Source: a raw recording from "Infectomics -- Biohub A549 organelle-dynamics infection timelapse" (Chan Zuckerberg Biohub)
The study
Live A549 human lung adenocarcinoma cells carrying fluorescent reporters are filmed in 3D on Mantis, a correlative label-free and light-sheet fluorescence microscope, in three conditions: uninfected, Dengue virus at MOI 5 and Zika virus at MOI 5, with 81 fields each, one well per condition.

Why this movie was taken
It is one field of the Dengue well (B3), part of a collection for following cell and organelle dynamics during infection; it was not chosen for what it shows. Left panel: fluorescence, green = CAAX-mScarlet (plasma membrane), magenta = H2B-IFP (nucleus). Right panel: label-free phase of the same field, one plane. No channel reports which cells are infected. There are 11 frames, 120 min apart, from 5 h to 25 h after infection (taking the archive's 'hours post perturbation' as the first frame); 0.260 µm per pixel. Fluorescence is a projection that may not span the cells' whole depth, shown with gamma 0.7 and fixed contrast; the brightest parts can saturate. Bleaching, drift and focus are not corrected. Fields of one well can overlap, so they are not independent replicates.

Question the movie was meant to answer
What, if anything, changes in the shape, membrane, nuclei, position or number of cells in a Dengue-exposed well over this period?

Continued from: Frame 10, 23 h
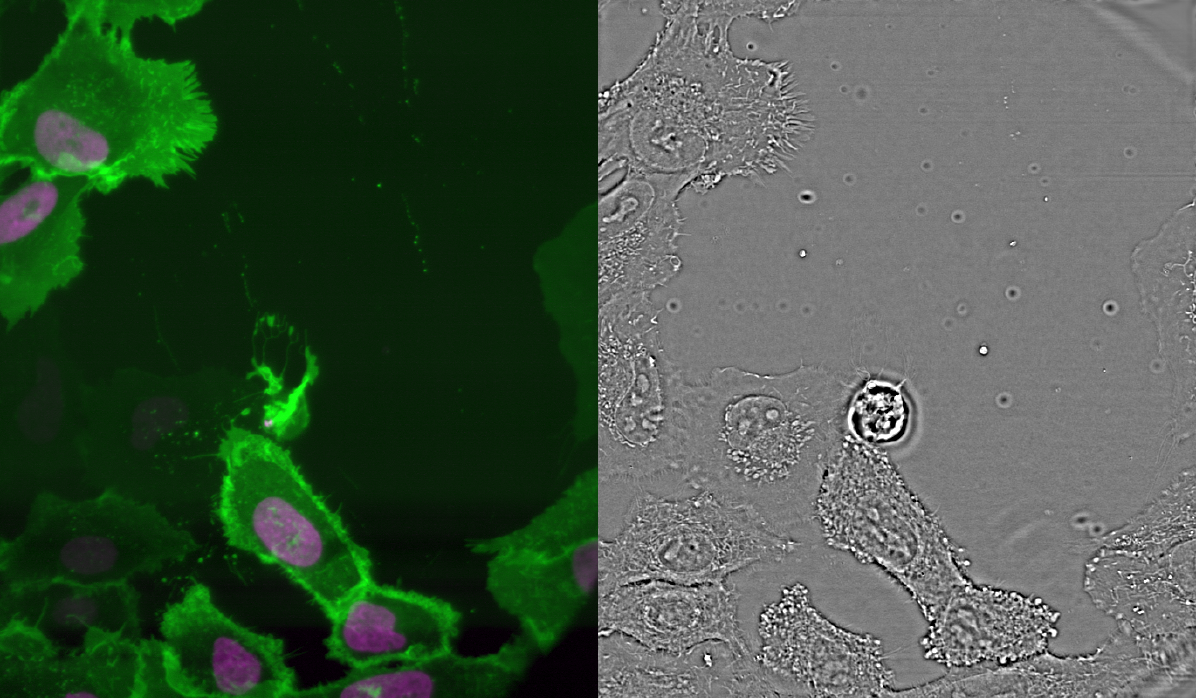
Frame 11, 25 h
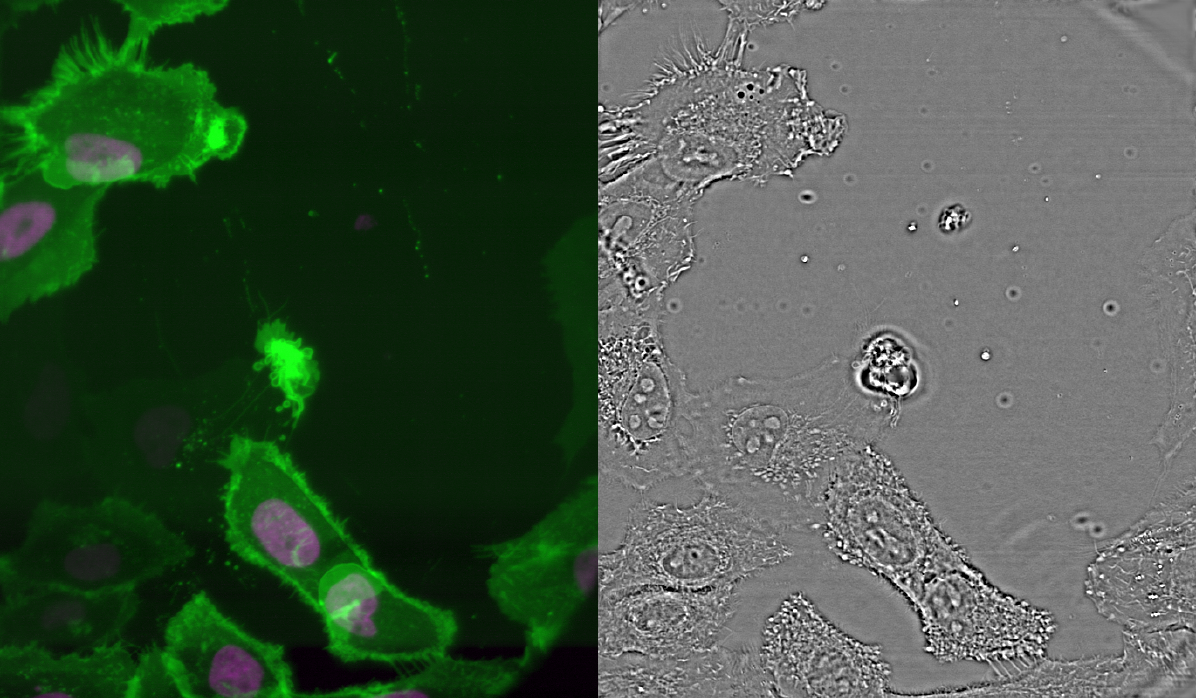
The collapsed cell is still contracting and blebbing, so its cortex remains active even after condensing. Its membrane is now a dense mass studded with ring-like blebs, and it has shifted about 12 µm farther from its intact neighbour along the old fibres. Actomyosin pressure probably drives the blebs. No distinct nucleus or condensed chromatin is visible in it, which favours dying over respreading, though its small sheet-like edge leaves this open. A separate granular body in the open space, with weak H2B and almost no membrane marker, is probably a chromatin-containing fragment of unknown origin.

The upper cell has repolarised: its fan of spikes has become a compact ruffled front while its opposite side withdrew, leaving long fibres. Coarse granules or vacuoles are now prominent in phase in cells along the left side, including the farther of the weakly labelled pair; stress, storage or a focus difference could contribute, and one frame cannot choose. The lower pair now overlaps, with membrane laid across one nucleus. In the nearer weakly labelled cell, membrane spots remain clustered beside the nucleus, a few brighter than before; most resemble its earlier vesicles, so uptake of debris remains only a possibility.

By 25 h, most cells remain spread with intact nuclei; no change here can be attributed to Dengue.

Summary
A549 cells move by extending actin-driven lamellae and ruffles, gripping the substrate, then contracting to pull the nucleus and rear forward, which leaves membrane-marked fibres. At 5 h they lay in flat islands around open space. A slender, lobed-nucleus cell crossed that space by 11 h and was gone by 13 h, leaving fresh fibres. A lower-island cell spread (7–11 h), built a forked front (15 h) and chose one branch (17 h). Its rear pulled away at 19 h; it collapsed by 21 h and was a dense, blebbing mass at 25 h, probably dying. The upper cell repolarised repeatedly. A weakly labelled cell rounded with clumped chromatin at 11 h and two small cells replaced it at 13 h, so it had very probably divided. A second faint nucleus appeared beside a nearly unlabelled cell by 17 h, by division or by arrival of another weak cell. Most other cells in view at 25 h remained spread with intact nuclei.

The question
This movie answers the question partly. Shape, membrane and position clearly change through spreading, ruffling, retraction and migration (5, 11, 15 and 25 h). Most nuclei move or deform but stay intact. Cell number in view reflects one very probable division (11–13 h), one possible division (by 17 h), one probable death (21–25 h) and cells crossing the field's edges, so no net growth or loss can be inferred. No cytopathic change shared by most cells appears in this field by 25 h. Whether Dengue causes anything seen here is not answered: infected cells are unmarked, and absence of damage does not mean absence of infection. In other work, A549 cells given Dengue-2 at MOI 5 were all infected at 28 h with no obvious difference in morphology from mock-infected cells (PMC3966871). Cells in uninfected fields of this dataset also ruffle, move and divide.

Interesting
1. Blebbing collapse is not unique to this field: another Dengue-well field shows several blebbing or refractile rounded cells at 23–25 h, some with fragmented chromatin, and coarse vacuoles are conspicuous in a third. The late frames examined from three uninfected fields show no such group of blebbing cells with fragmented chromatin. This may be early virus-induced death, or well, density or chance differences; confidence is low, with few fields and one well per condition. Test: score deaths and vacuoles blind across all fields and replicate wells, then stain viral envelope or NS3.

2. The lobed-nucleus cell's nucleus travelled about 110 µm in 2 h, between 9 and 11 h, far faster than its neighbours' roughly 5–30 µm. It may be a distinct elongated migratory state, perhaps linked to abnormal ploidy. The fast run is fairly certain; the link to nuclear shape is a guess. Test: track speed against DNA content and nuclear shape at shorter intervals.

3. Before 17 h the nearly unlabelled cell carried many membrane-marked vesicles; afterwards most were in the one of two cells with the stronger H2B signal. Either a dividing cell shared its vesicles and histone signal unequally, or a second weak cell moved in; arrival may explain both differences more simply, while the shared territory and dense spot between them favour division. Test: image every few minutes from 15 to 17 h with a midbody or spindle marker.

